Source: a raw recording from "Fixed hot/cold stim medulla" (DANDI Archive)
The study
The authors image calcium in live larval zebrafish by two-photon microscopy while the water flowing past is warmed and cooled, to ask how medulla neurons represent hot and cold. Optical planes are recorded one after another, each during its own run of the same sequence.

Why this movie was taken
It is one routine plane (index 0) of fish 85, 6 days old, nac -/-, Elavl3-H2B:GCaMP6s, not selected for what it shows. It is aimed at the medulla but can include neighbouring regions. The indicator sits in neuronal nuclei; each small spot is a nucleus, brighter when its neuron is active. One grey panel, 171 frames, each a 6.3 s average, 0-1068 s; pixels 0.893 µm. Averaging hides fast events; speckle is photon noise; motion and bleaching are uncorrected and focus can drift. Contrast is fixed; orientation may be rotated or mirrored. Approximate temperatures (°C): 24.5 to 28 s; 18.5 at 78 s; 25.0 at 105 s; 23.5 at 135 s; 30.3 at 159 s; 28.3 at 194 s; 33.4 at 215 s; near 32.3 during 252-319 s; near 18 during 413-496 s; near 25.3 during 543-625 s; near 32.2 during 657-735 s; near 25 during 809-866 s; near 18 during 921-971 s; 29.1 at 1006 s; 25.4 at 1051 s; 30.1 at 1068 s.

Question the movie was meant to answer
Does nuclear fluorescence change with water temperature in this plane, and if so, where and when?

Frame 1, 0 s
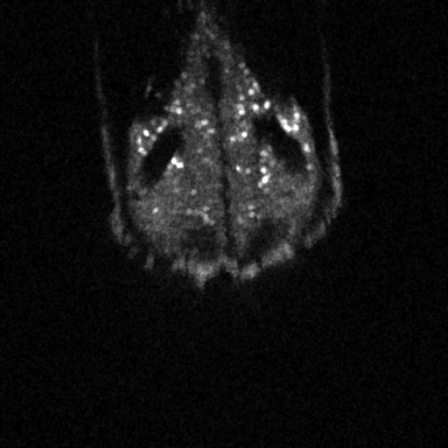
The animal is a 6-day-old zebrafish larva whose neurons carry GCaMP6s in their nuclei, so a nucleus brightens as calcium rises with its neuron's firing. The signal builds and fades over seconds, reporting sustained activity rather than single spikes. Earlier larval work shows that trigeminal sensory neurons detect heat and pass it to the hindbrain, where separate groups respond to warming, to cooling or to the rate of change, and help shape swimming. Here, warm and cool water tests whether neurons in this plane do the same.

The paired halves of the brain lie on either side of a dark midline and narrow to a point at one end, probably the medulla tapering toward the cord, though the plane may include other regions. The elongated dark areas on each side have few labelled nuclei and are probably neuropil or fibre tracts.

The water is at its roughly 24.5 °C baseline. Most nuclei are dim, while a minority shine, clustered around the dark areas on both sides and scattered near the midline and taper. They may belong to tonically active neurons, but high indicator expression would look the same, and the blur in this first frame suggests that the fish may be moving, so swimming or a shifted depth could also explain them. One frame cannot separate these, nor show temperature tuning; the cooling toward 18.5 °C by 78 s offers the first test.

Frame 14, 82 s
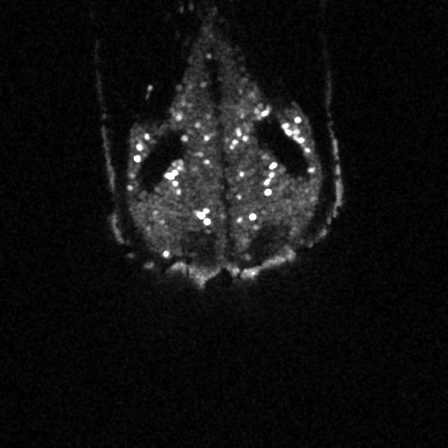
Cooling recruits a few neurons gradually, and a sudden movement-linked burst then adds many more, so only part of the extra activity at 82 s can be credited to cold. While the water stayed near 24.5 °C, activity shrank by 25-38 s to small groups bordering the dark areas on both sides. As it cooled, nuclei beside the midline, medial to the dark areas and near the blunt end brightened one by one from about 44 s, with no sign of movement, which fits a response to cold.

At 69 s the tissue blurs and the dark areas look smaller, and at 75 s recruitment peaks, with nuclei shining along the taper, around both dark areas and beside the midline. A swim or struggle near the 18.5 °C trough, perhaps provoked by cold, would fire motor and arousal circuits together, although a brief change of depth probably adds to the picture. By 82 s the taper is already dimming, while blunt-end and medial groups remain bright.

Some blunt-end neurons were also bright at 6-13 s, before cooling, then dimmed and returned, so their activity is not exclusive to cold. The tonic-activity or high-expression reading fits only the persistent groups, since many other nuclei dimmed at constant temperature. Repeated cooling must test tuning.

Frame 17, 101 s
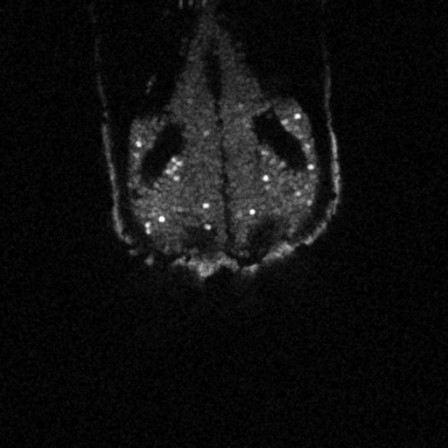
As the water rewarms from its 18.5 °C trough toward 25 °C, most of the neurons recruited around the cold pulse are falling quiet. Those along the taper fade first, largely by 94 s, while clusters nearer the blunt end and along the dark areas stay bright longer and weaken mainly by 101 s. The early taper loss fits the end of the swim or struggle at 69-75 s; the slower loss elsewhere fits cold drive being withdrawn, with nuclear calcium and slow GCaMP6s clearing over seconds.

A smaller set goes the other way. On one side near the blunt end, a lateral nucleus lights up by 88 s and a pair farther out by 94 s, all still bright at 101 s; on the opposite flank another lateral nucleus lights up at 94-101 s. Two of the first three sites had also been bright at 13 s and again near 57-63 s, so those neurons do not need warming. The remaining one of the pair and the opposite nucleus were dark until now, and may respond to warming or to the end of cold. The tissue shifts by about 3 µm between 88 and 101 s, so a focus change could exaggerate the final losses. Warming after 135 s will test them.

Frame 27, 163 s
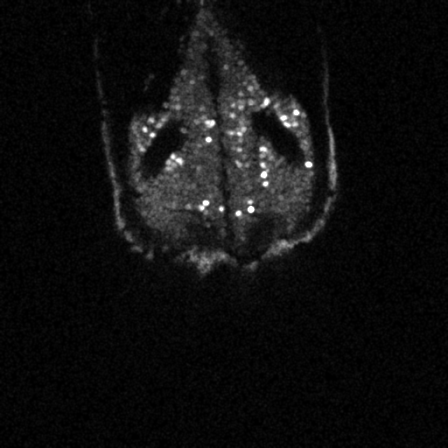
Two brief, widespread bursts that accompany tissue movement dominate the heating ramp, so heat itself is not shown to drive them. The population was quiet at 132 s, with mainly the groups bordering the dark areas bright. At 138 s, when heating has only just begun and the water is still near 24 °C, the tissue shifts and blurs, and nuclei light up along the taper, beside the midline and around both dark areas. By 144 s the taper is fading while nuclei flanking the midline near the blunt end and a short column medial to one dark area shine; many are dim at 151 s although warming continues.

At 157 s the tissue blurs and shifts again, and at 163 s, near 30 °C, much the same territories shine. The neurons are therefore not simply tracking temperature. Swims or struggles, which heat may provoke, explain paired bursts and tissue shifts best, and the first frame's bright nuclei form nearly the same pattern. A brief change of depth probably adds nuclei, but medial and blunt-end cells that outlast the shift at 144 s argue for real firing as well.

The lateral neurons that appeared during rewarming faded by 132 s and do not clearly return, so if warming drove them, it must be warming out of cold.

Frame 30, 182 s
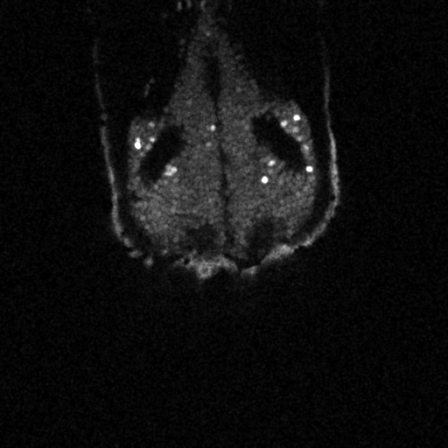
Most of the neurons recruited at 163 s fall silent within about 20 s, although the water has only eased from roughly 30 °C toward 28.3 °C at 194 s and is still well above baseline. Sustained warmth therefore does not hold them active. The tissue settles back toward its earlier position over the same interval, so they most simply fired with a swim or struggle that has ended; a response to fast heating that adapts remains possible but has not been separated from it.

Nuclei toward the taper fade first, by 170 s, though refocusing after the shift at 163 s may sharpen that loss. The blunt-end clusters go quiet by 176 s. Some midline nuclei between the dark areas stay bright or brighten at 170-176 s, then largely dim by 182 s. After the cold pulse, blunt-end neurons were among the last to fade, so the order of decay is not fixed.

Groups bordering the dark areas persist, as does one nucleus of the medial column. A lateral nucleus on one flank, bright from 170 s, could be a sustained warm response, but tissue drift could also have brought it into focus.

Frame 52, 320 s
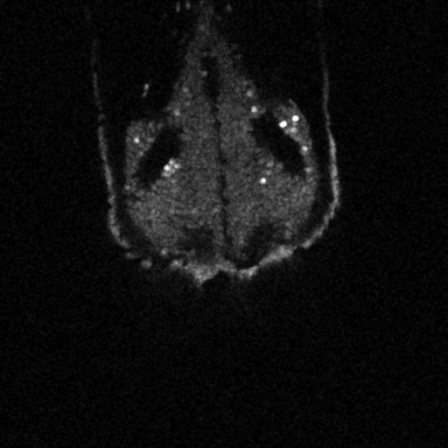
The wide recruitment seen at 163 s returns twice, once late in heating and once at steady heat, each time with a jump of the tissue, so it follows movement more closely than temperature. At 207 s activity has shrunk to a few nuclei bordering the dark areas. At 214 s, near 33 °C, the tissue jumps by nearly 5 µm and nuclei shine along the taper, around both dark areas and beside the blunt-end midline; most are dim again by 220 s. At 258 s, with the water holding near 32.4 °C, tissue jump and burst recur. In restrained larvae, groups of hindbrain neurons fire with swimming (PMC6134141), so swims or struggles are the likeliest cause, though the tail was not recorded and the changed depth probably adds nuclei.

Between bursts, sustained heat holds only local groups active. A tight cluster medial to one dark area brightens abruptly at 258 s, stays strong to about 276 s as the tissue settles, and is weaker by 320 s. Its activity therefore probably outlasts the movement rather than building with heat. Such swings also show that fixed high expression cannot alone explain these groups.

The lateral nucleus flagged at 170 s is faint at 207 s, bright at 226 s and weak by 320 s, arguing against sustained warm tuning.

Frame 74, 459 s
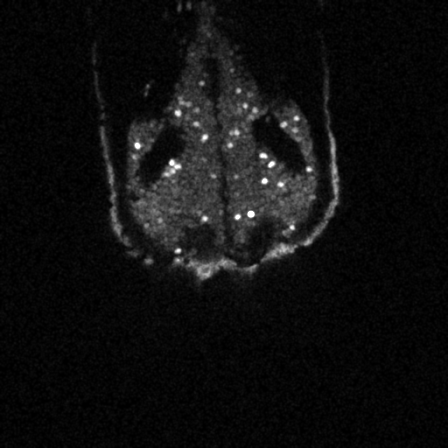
Cooling recruits neurons across both sides of this plane again, and the response outlasts the temperature change. As water falls from about 32 °C toward 18 °C, a nucleus beside the midline and a few medial to the dark areas brighten by 364 s, and more join by 390 s, when the response is near half its peak and the water near 22 °C. Recruitment is widest at 415-433 s, as the 18 °C plateau begins, from the taper to the blunt end. By 459 s, still near 18 °C, many have dimmed, but the midline nucleus and several medial to both dark areas remain active.

This probably combines a sustained cold drive with an adapting response to cooling. Unlike the brief bursts at 163, 214 and 258 s, it builds over about a minute, without a tissue jump or blur, and in a largely different set of nuclei. Cold is therefore much likelier than movement here, although cold-evoked arousal could still contribute.

Neurons at the blunt end are mixed. A pair flares at 346 s and lateral nuclei fire at 351-364 s; nearly all are quiet at 390 s. Then several on both sides fire steadily from about 402 s to 446 s. The early flares fit spontaneous activity or arousal better than temperature; the later group may be driven by cold.

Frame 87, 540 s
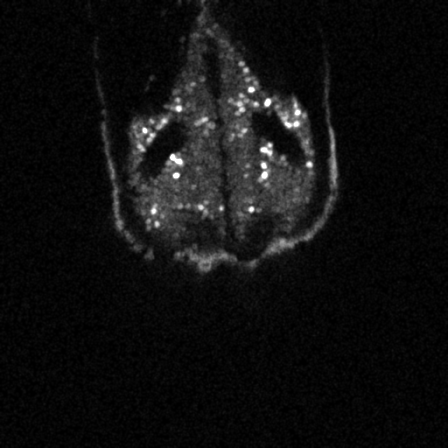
Sustained cold holds a set of neurons active, and rewarming shuts them off. At about 18 °C, the midline nucleus near the blunt end and the clusters medial to the dark areas stay bright through 484 s, and most persist at 503 s as warming begins. By 515 s, near 21 °C, nearly all have dimmed, even though the tissue has barely moved. This strengthens the case for sustained cold drive, with slow indicator decay explaining the lag. The groups bordering the dark areas fade too, so they are not continuously active.

With the water still warming, one lateral nucleus near the blunt end lights up on one flank at 521 s, and by 528 s a lateral cluster follows on the other. One nucleus on each flank sits at a site that lit up during the 94-101 s rewarming and stayed dark during heating at 138-163 s. They probably respond to release from cold, or to warming within the cool range.

By 540 s, near 25 °C, neurons shine along the taper, around both dark areas and beside the midline, in the pattern of the bursts at 163, 214 and 258 s. The tissue again jumps and blurs, so a swim or struggle is the likeliest cause, and refocusing may add nuclei. A nucleus at the midline site is bright again, so it may not be purely cold-driven.

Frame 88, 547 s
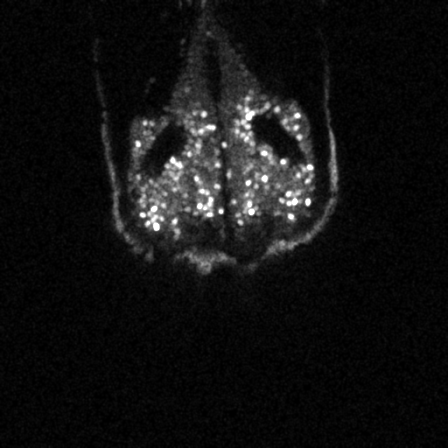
Neurons across the blunt half of the brain fire together on both sides as the water settles near 25 °C after its climb from 18 °C. Within one 6 s average, dozens of nuclei light up between the dark areas and the blunt end, most densely beside the midline and in the lateral clusters of both flanks. The lateral group at 528-534 s lies inside this territory, but its brightest member is not among the nuclei that shine now, so the burst recruits many new cells rather than enlarging that response. Its pattern also differs from the 540 s burst and from the cold response. Rewarming or the end of cold may have triggered it, but such a large, synchronous burst just after the 540 s shift also fits a struggle or swim with arousal, its nuclear signal peaking late.

Nuclei along the taper vanish at the same time, and the column medial to one dark area breaks up. The loss is fast for nuclear GCaMP6s, and the tissue moves partly back, so refocusing probably contributes. Yet the taper also faded within one frame after the bursts at 138 and 214 s, so brief firing that has stopped could account for much of it.

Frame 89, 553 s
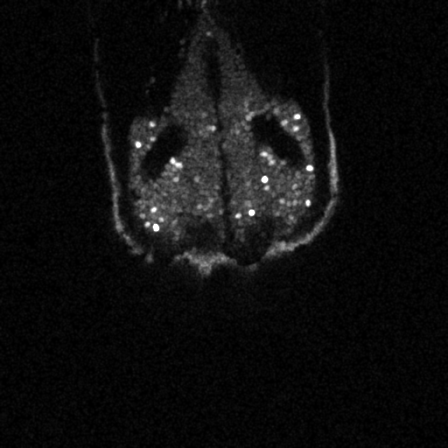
The burst collapses within one 6 s average while the water holds near 25.3 °C, so the wide recruitment was transient and did not encode this temperature. Most nuclei flanking the midline and those medial to both dark areas toward the taper fall to near background. In one lateral blunt-end cluster, several nuclei remain recognisable in place but much dimmer. With the landmarks nearly still, this is mostly a real fall in calcium after firing stopped, although a slight depth change could add to it. A swim or arousal episode ending, or a rapidly adapting response to rewarming, would both fit.

A sparse set stays bright: nuclei bordering both dark areas, a few in each lateral blunt-end group and a pair beside the midline on one side only. These neurons may still be firing, or started from higher calcium.

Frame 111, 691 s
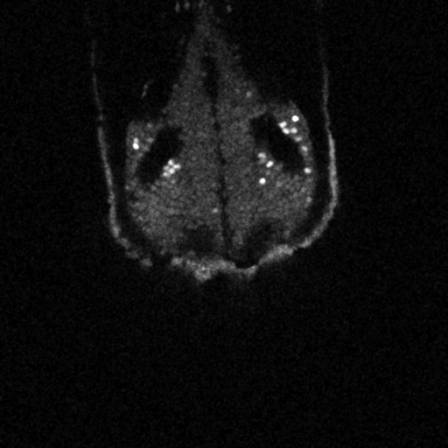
The same wide burst appears three times, first at constant temperature, so heating is not needed to produce it. At about 25.3 °C the population thins from 578 s to 597 s, when mainly groups bordering the dark areas stand out. At 609 s, with the water still steady, the tissue blurs, and at 616 s nuclei shine along the taper, around both dark areas and beside the midline; by 622 s most are dim, leaving a blunt-end midline pair on one side and brighter bordering groups. At 641-647 s, as the water climbs toward 32 °C, blur and a jump of about 3 µm bring the pattern back, and at 666 s, on the 32.2 °C plateau, it comes a third time, blurred again. By 691 s mainly the bordering groups persist.

These patterns closely resemble those at 138, 163, 214 and 258 s. Swims or struggles are the likeliest common cause. Heat may make them more frequent, but the 616 s burst came before it. A brief depth change probably adds to each burst, yet the midline pair and bordering groups outlast the blur, so firing contributes.

The lateral blunt-end nuclei that lit up during rewarming from cold stay dim on this climb, so they are not general warming detectors.

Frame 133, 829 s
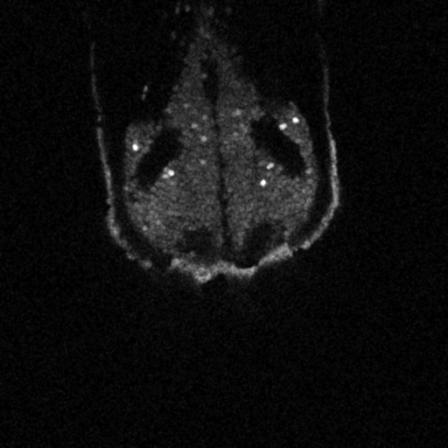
A partial cooling, from about 32 °C to 25 °C, recruits a small, weak set of neurons rather than the broad response seen on the way to 18 °C. Before that, on the steady 32 °C plateau, another brief burst accompanies movement: at 723 s the tissue blurs and nuclei shine along the taper and both dark areas, at 729 s a blunt-end midline pair is bright on one side, and by 735 s activity is back to the bordering groups. Such bursts therefore need no temperature change.

As the water cools, scattered nuclei beside the midline, between the dark areas and toward the taper become detectable by 785 s and appear on both sides by 804 s. Several remain faintly active at 829 s, about 20 s into the 25 °C plateau. They lie mostly at sites that were bright in the 18 °C cold, so the cold-active population is probably engaged weakly by milder cooling, although release from heat or a slight depth change could help reveal them.

Their sparseness contrasts with the 547 s burst at the same temperature, so absolute temperature alone does not explain all recruitment.

A lateral blunt-end nucleus flares on one side at 804 s and fades by 829 s, probably spontaneously. One lateral bordering nucleus dims at 760-785 s, then recovers, while other bordering groups also fluctuate without following temperature.

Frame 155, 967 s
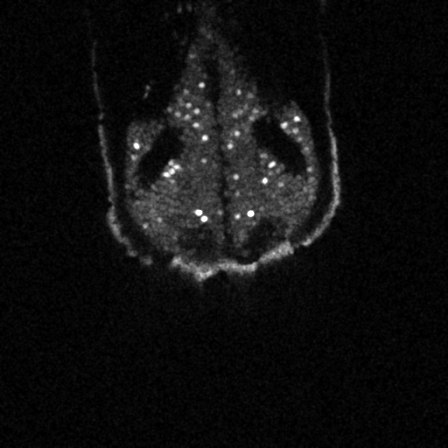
Deep cooling recruits neurons on both sides for a third time, and many stay active while the water remains cold. At the end of the 25 °C plateau, the population is sparse. The response is near half its peak by about 890 s, with the water near 22 °C, much as in the previous deep cooling; by 898 s nuclei appear along the midline, toward the taper and around both dark areas. By 924 s the response is broad and strong, and it largely persists at 942 s. At 967 s, still near 18 °C, many nuclei are weaker but remain visible at the same sites. Landmarks barely move and the image stays sharp, so this is mainly calcium, probably a sustained cold drive with partial adaptation. The same nuclei as at 415-459 s return, which makes chance swimming unlikely, though cold-evoked arousal remains possible.

Near the blunt end, a nucleus beside the midline on one side is already bright by 880 s, and two on the other side brighten by 898-911 s; all three stay bright through 967 s. Some lateral blunt-end nuclei fire only early in the cooling, at about 867-904 s, and others flare singly. Bordering clusters also gain active members, so some of those neurons probably do follow cold.

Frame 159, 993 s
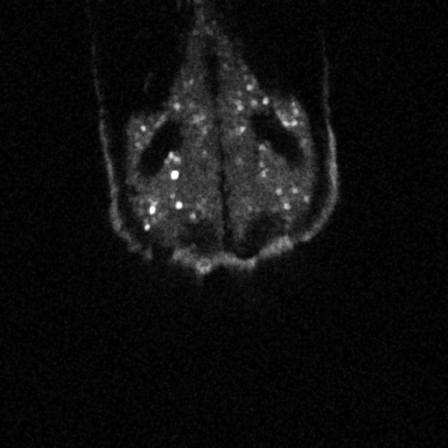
Rewarming shuts off cold-active neurons and recruits a different set on both sides. As water climbs from about 18 °C, taper nuclei and clusters around the dark areas weaken by 980 s. The three bright blunt-end midline nuclei still shine then, but fall to a faint remnant by 986 s and are not discernible at 993 s. This strengthens the case that they receive sustained cold drive, with slow indicator decay adding to the lag.

By 986 s, before any large shift, lateral blunt-end nuclei light up on both flanks, along with one nucleus medial to a dark area that is intense by 993 s. Similar lateral sites lit up during rewarming at 88-94 s and 528 s, yet stayed mostly dim on heating from 25 to 32 °C. They probably respond to release from cold, or to warming within the cool range.

At 993 s the tissue moves or refocuses, so newly seen nuclei near the dark areas and taper are less certain; a swim may contribute.

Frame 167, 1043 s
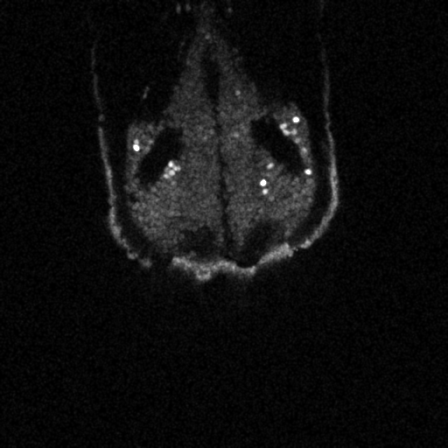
Two brief bursts with tissue movement follow the lateral rewarming response. By 999 s, with the tissue displaced by about 5 µm since 986 s, nuclei shine along the taper and around both dark areas, much as in earlier movement-linked bursts; most collapse by 1011 s, just past the 29.1 °C peak. A swim or struggle is likelier than warming itself, and a return of focus could exaggerate the collapse. Lateral blunt-end nuclei are already weakening on both sides at 999 s while the water still warms. They therefore probably respond to release from cold or early warming and then adapt, rather than signalling warmth itself. The intense medial nucleus outlasts them but is not discernible by 1018 s.

At 1018 s, near the end of the warm period, blur accompanies a second burst along the taper and dark areas, so movement and refocusing are again likely contributors. A small cluster beside the blunt-end midline flares on one side at 1024 s and is gone by 1037 s, while a midline pair between the dark areas flares at 1030-1037 s; both fit swimming or arousal better than sustained temperature drive. By 1043 s mainly the bordering groups remain, and this partial cooling evokes no broad, lasting response, in line with the weak recruitment at 829 s.

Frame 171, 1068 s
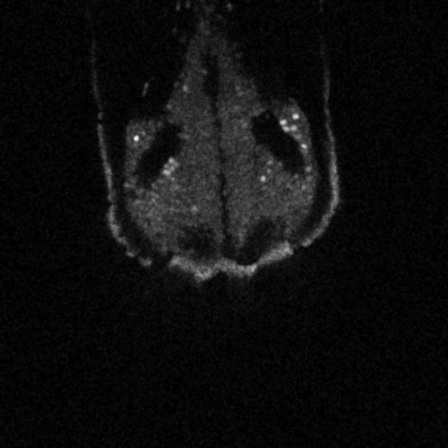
The neurons bordering the dark areas wind down as the water turns from about 25.4 °C at 1051 s to 30.1 °C. One medial nucleus on one side is already fading by 1049 s, before rewarming, and the rest of that side's medial group falls to 1068 s; the opposite medial cluster weakens mainly by 1062 s. This probably continues the decay of the 1018 s episode, though heat may add to it. Several lateral nuclei persist better, but one at the edge of a dark area also declines steadily. Within one lateral pair the brighter partner fades while its neighbour brightens at 1068 s, so adjacent neurons may be driven separately, unless a small depth shift favours one.

Heating evokes no broad response by 1068 s, only a faint nucleus or two beside the blunt-end midline and on the taper, which a slight tissue shift could explain. The tissue makes no sudden jump either, in keeping with wide bursts that need movement rather than warming. With slow GCaMP6s, the movie may also end too early.

Overall, temperature does recruit this plane: broadly and repeatedly with deep cooling, and narrowly with rewarming from cold. The other wide bursts accompany tissue movement at warm, cool and constant temperatures alike, and cannot be assigned to heat.

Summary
Nuclear GCaMP6s reports slow, sustained firing in a bilateral neuron population, probably medullary, though only atlas registration could confirm this. Between episodes, activity thins to small groups bordering the paired dark areas, probably neuropil or fibre tracts. These groups wax and wane.

Deep cooling recruits neurons broadly, gradually before 69 s and again at 415-433 and 924-942 s. The two longer responses build over about a minute without tissue jumps and reach half their peak near 22 °C. On the cold plateaus many neurons dim, but those beside the midline and medial to the dark areas stay active until rewarming. Partial cooling to 25 °C engages the same population weakly (829 s).

A second pattern, along the taper and around the dark areas, flashes for 6-12 s with tissue jumps or blur, at 75, 138, 163, 214, 258, 540, 616, 647, 666, 723, 999 and 1018 s. It occurs during heating but also at constant temperature (258, 616, 723 s), so swims or struggles, plus a brief change of depth, explain it better than heat. Rewarming from cold engages a few lateral blunt-end neurons. A separate large burst at 547 s mostly collapses by 553 s.

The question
Yes for cold, not shown for heat. The best evidence is deep cooling: broad recruitment of the same nuclei on both sides recurs at 415-433 and 924-942 s, a subset stays bright through 484 and 967 s, and signal falls on rewarming by 515 and 993 s. Two other planes of this fish and two planes from other fish also show most active nuclei at the coldest times. Rewarming from cold brings one lateral blunt-end nucleus on each flank into activity three times (94-101, 521-528, 986-998 s). No heat-sustained population appears, and the wide bursts during heating (163, 214, 647 s) match bursts at steady temperature. At about 25 °C, the plane is crowded at 547 s but sparse at 829 s, so absolute temperature alone cannot explain all activity. Swimming was not recorded here, so heat could still act by provoking movement, and small depth changes remain uncorrected. Single-neuron tuning remains unproven.

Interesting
1. Rewarming from cold and heating engage different neurons: one lateral blunt-end nucleus per flank lights up at each of three rewarmings, yet stays dim on heating from 25 to 32 °C. They may signal relief from cold, or warming within a cool range. One of them also flashed once during cooling (351 s), and neighbouring lateral nuclei often fire in cooling, so confidence is moderate. Matched ramps from different starting temperatures, with motion-corrected traces, would test this.

2. The 547 s burst is synchronous, bilateral and followed by rapid dimming. It could be a state change, such as arousal after a struggle. Another plane of the same fish shows a comparable burst near 597 s at steady 25 °C and none at 547 s, so rewarming is not a reliable trigger. Confidence in the burst is high, in its cause low. Tail tracking, or repeating the ramp in a paralysed fish with fictive motor recording, would separate sensory from motor drive.

3. The flashing taper pattern recurs in nearly the same nuclei at any warm or intermediate temperature, yet not on the long cold plateaus. It may be a swim-linked ensemble that cold suppresses. Confidence is moderate that movement accompanies it, and low that all its nuclei fire, because the plane shifts at the same moments. Volumetric imaging with tail tracking would settle this.

